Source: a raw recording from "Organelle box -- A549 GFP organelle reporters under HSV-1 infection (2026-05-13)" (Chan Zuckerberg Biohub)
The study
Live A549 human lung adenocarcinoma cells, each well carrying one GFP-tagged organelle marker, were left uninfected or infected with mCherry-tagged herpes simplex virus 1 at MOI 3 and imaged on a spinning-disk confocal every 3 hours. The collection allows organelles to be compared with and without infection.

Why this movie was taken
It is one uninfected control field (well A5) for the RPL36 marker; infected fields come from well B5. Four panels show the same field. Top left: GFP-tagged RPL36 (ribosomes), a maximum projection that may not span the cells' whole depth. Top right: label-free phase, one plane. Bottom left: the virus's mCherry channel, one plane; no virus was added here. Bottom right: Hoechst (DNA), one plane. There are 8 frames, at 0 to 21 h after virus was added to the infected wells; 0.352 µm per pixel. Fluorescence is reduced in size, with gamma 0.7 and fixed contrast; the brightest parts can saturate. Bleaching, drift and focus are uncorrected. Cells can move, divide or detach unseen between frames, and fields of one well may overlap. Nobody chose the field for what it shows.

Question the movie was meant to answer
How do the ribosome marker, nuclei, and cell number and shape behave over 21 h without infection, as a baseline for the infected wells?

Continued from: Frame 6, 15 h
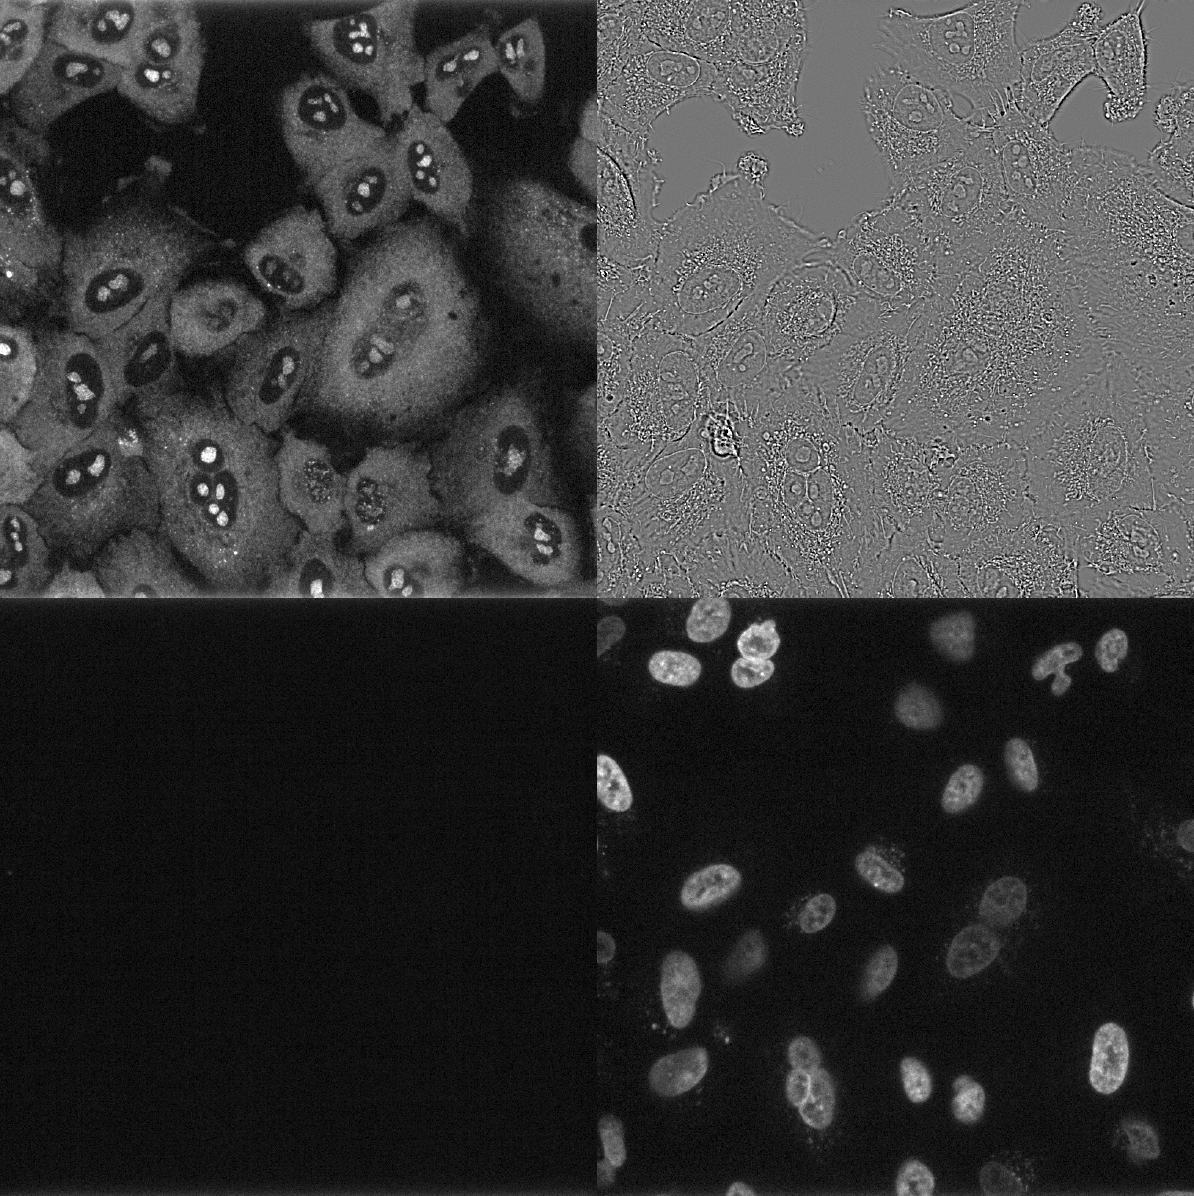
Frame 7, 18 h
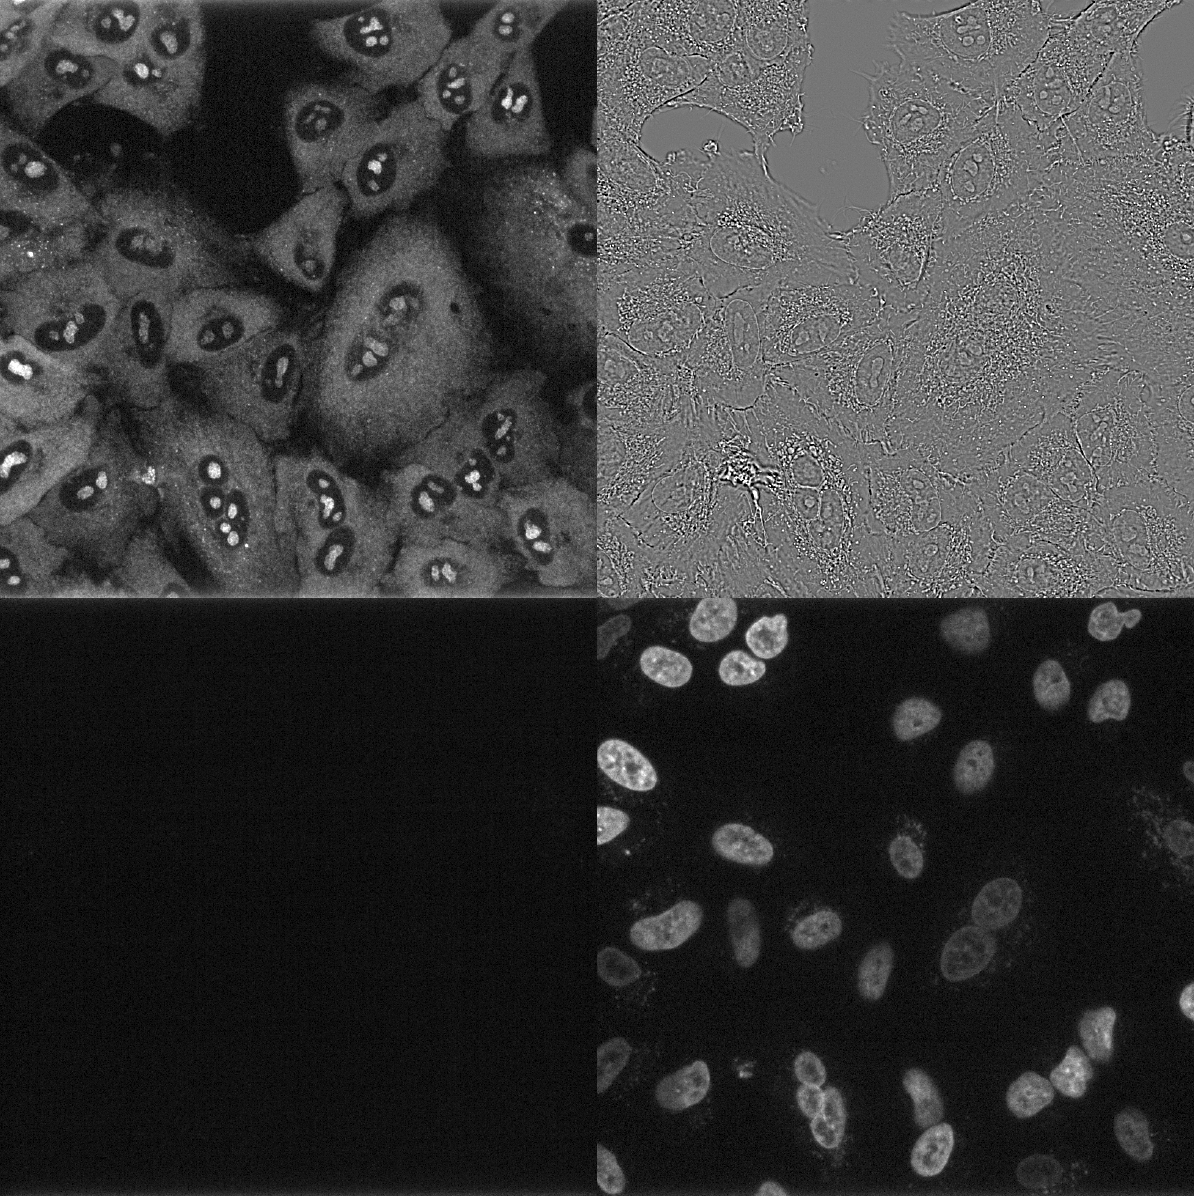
The daughters born by 15 h have finished rebuilding their nucleoli. The fine RPL36 grains beside the three-nucleus cell are gone, and every nucleus there now has a few compact nucleoli in cleared nucleoplasm, as expected if grains coalesce while rRNA transcription and nuclear import recover. To their right, two smaller, adjacent nuclei replace one large, Hoechst-bright nucleus. That cell probably divided unseen, though the neighbours moved enough to make sister pairing uncertain.

At the upper right a third nucleus, with a stalked bud, joins two smoother ones. Either a cell migrated in from the edge or the branched nucleus moved and reshaped, so whether that branching was lasting is unresolved.

Left-hand cells keep advancing: their nuclei shift toward the gap, and their sheet now meets the upper cluster, enclosing a bare patch. The refractile body has become ragged and carries RPL36 and Hoechst specks, favouring cell remains.

No cell is rounded in mitosis. The multinucleate cells persist undivided, and mCherry stays empty.

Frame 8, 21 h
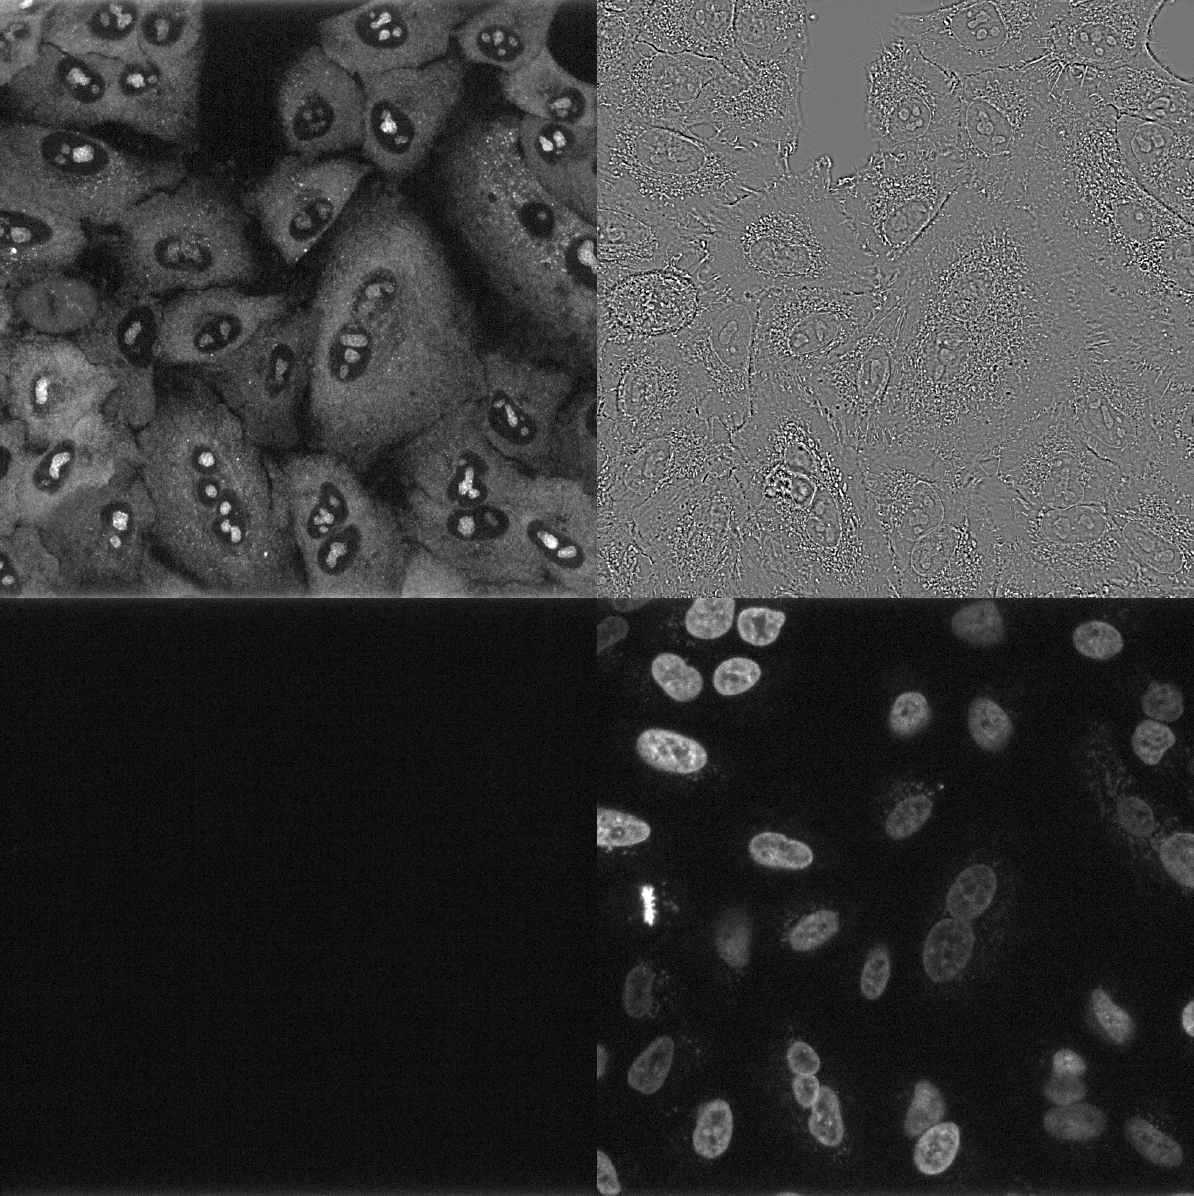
A left-hand cell has gone from interphase to metaphase in under 3 h, so division continues as the patch fills. At 18 h it had a large, elongated nucleus with several nucleoli; now its chromosomes form one dense plate, seen edge-on, in a rounder, granular body. Its RPL36 is diffuse and dim with no nucleoli, as at 9 h, consistent with CDK1-driven nucleolar dispersal and envelope breakdown. The projection may miss part of the rounded cell, so the dimness need not mean ribosome loss.

Cells have spread across the small enclosed patch and narrowed the larger gap. At the upper right the stalked bud is no longer visible; three compact nuclei lie in new positions, so that bud probably resolved or moved out of view. The refractile remains now lie over or inside the three-nucleus cell and have lost their RPL36 and Hoechst specks; clinging debris or engulfment is possible.

The multinucleate cells end undivided. The three-nucleus cell's nucleoli remain bright, while the two-nucleus cell's are still distinct but less than half as bright as at 0 h. The daughter whose nucleoli had faded at 15 h shows them clearly. In this uninfected field, then, nucleated cells lost their nucleoli completely only in apparent mitosis, and nucleoli reformed afterward; mCherry stays empty.

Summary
RPL36 follows the known ribosome assembly route: it concentrates in nucleoli, where large subunits are built, is sparse in nucleoplasm, and fills the cytoplasm, where ribosomes translate. Nucleated interphase cells kept this arrangement from 0 to 21 h, while nucleoli changed number, shape and brightness. Mitosis interrupted it. A probable mitotic cell at 3 h had become a pair with several small nucleoli by 6 h. Metaphase and anaphase cells at 9 h lacked nucleoli, and by 12 h flat daughters occupied their places with compact nucleoli and cleared nucleoplasm. At 15 h, one new pair still held fine RPL36 grains, gone by 18 h. Another metaphase cell appeared at 21 h. This fits CDK1 silencing rRNA transcription [PMC4449194], then nucleolar reassembly on mitotic exit, although CDK1 was not measured. Division, migration and spreading turned a loose patch into a nearly continuous sheet: RPL36-marked area rose from about 55% to 90% of the field. Two multinucleate cells never visibly divided. One narrow cell without a visible nucleus shrank from 0 to 9 h and was replaced at 12 h by a refractile body, probably its remains.

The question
Largely answered for this field. Interphase nucleoli persist, and complete loss was seen only in mitotic or probably mitotic cells (0, 3, 9, 21 h), with recovery by 3, 6, 12 and 15–18 h. One interphase daughter's nucleoli faded to cytoplasmic brightness at 15 h and were clear again by 18 h, so faint nucleoli alone are not a sign of infection. Nuclei stay mostly smooth ovals, but lobed, budded or branched forms occur without virus at most times. Probable unseen divisions replace nuclei of 270–320 µm² with pairs of about 130–215 µm² each. Visible nuclei rise from the mid-twenties to about forty, counting those cut by the edge; migration and multinucleate cells mean this is not a division rate. Cells flatten and close gaps, rounding for mitosis. mCherry stays at background. Another field of the same well likewise filled in with no mCherry, whereas one infected field (B5, field 5) showed strong mCherry by 12 h, RPL36-marked area falling from 67% to 36% by 21 h, and many nuclei with Hoechst at their rims. One field per condition, 3 h intervals and uncorrected focus and bleaching limit these comparisons.

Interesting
1. The narrow cell between the left-hand cells and the three-nucleus cell carries cytoplasmic RPL36 and Hoechst specks but no nucleus or nucleolus for at least 9 h before it collapses. It may be a fragment left by uneven division or tearing; its origin was not seen. Its lack of a visible nucleus is clear at 0–9 h; its death is probable. Earlier, faster imaging with a membrane marker and a caspase or membrane-integrity dye would test this.

2. Both multinucleate cells stay undivided while neighbours divide. Failed cytokinesis can activate p53 and p21 in A549 [PMC5287111], but primary fibroblasts can cycle after it when damage is avoided [PMC554097], and 21 h may be shorter than these cells' cycle. The two-nucleus cell's nucleolar RPL36 also falls by nearly half by 9 h, then changes little; its cytoplasm and Hoechst dim too as its nuclei enlarge by about a quarter, so flattening or focus may explain much of it. Persistence is certain, arrest or reduced ribosome assembly is not. Longer tracking with FUCCI, p21 staining, full z-stacks and nascent-rRNA labelling (5-ethynyluridine) would test these.

3. Several cells carry cytoplasmic Hoechst specks, and the large right-hand cell has RPL36 puncta from 9 h onward; a multinucleate cell in another control field has them too. Lysosomal dye, mitochondrial DNA, mycoplasma or ingested debris could explain the Hoechst; ribophagy or tag aggregates could explain the RPL36. The specks are clear, their identity unknown. LAMP1 and TFAM co-staining, mycoplasma PCR and autophagy inhibition would help.

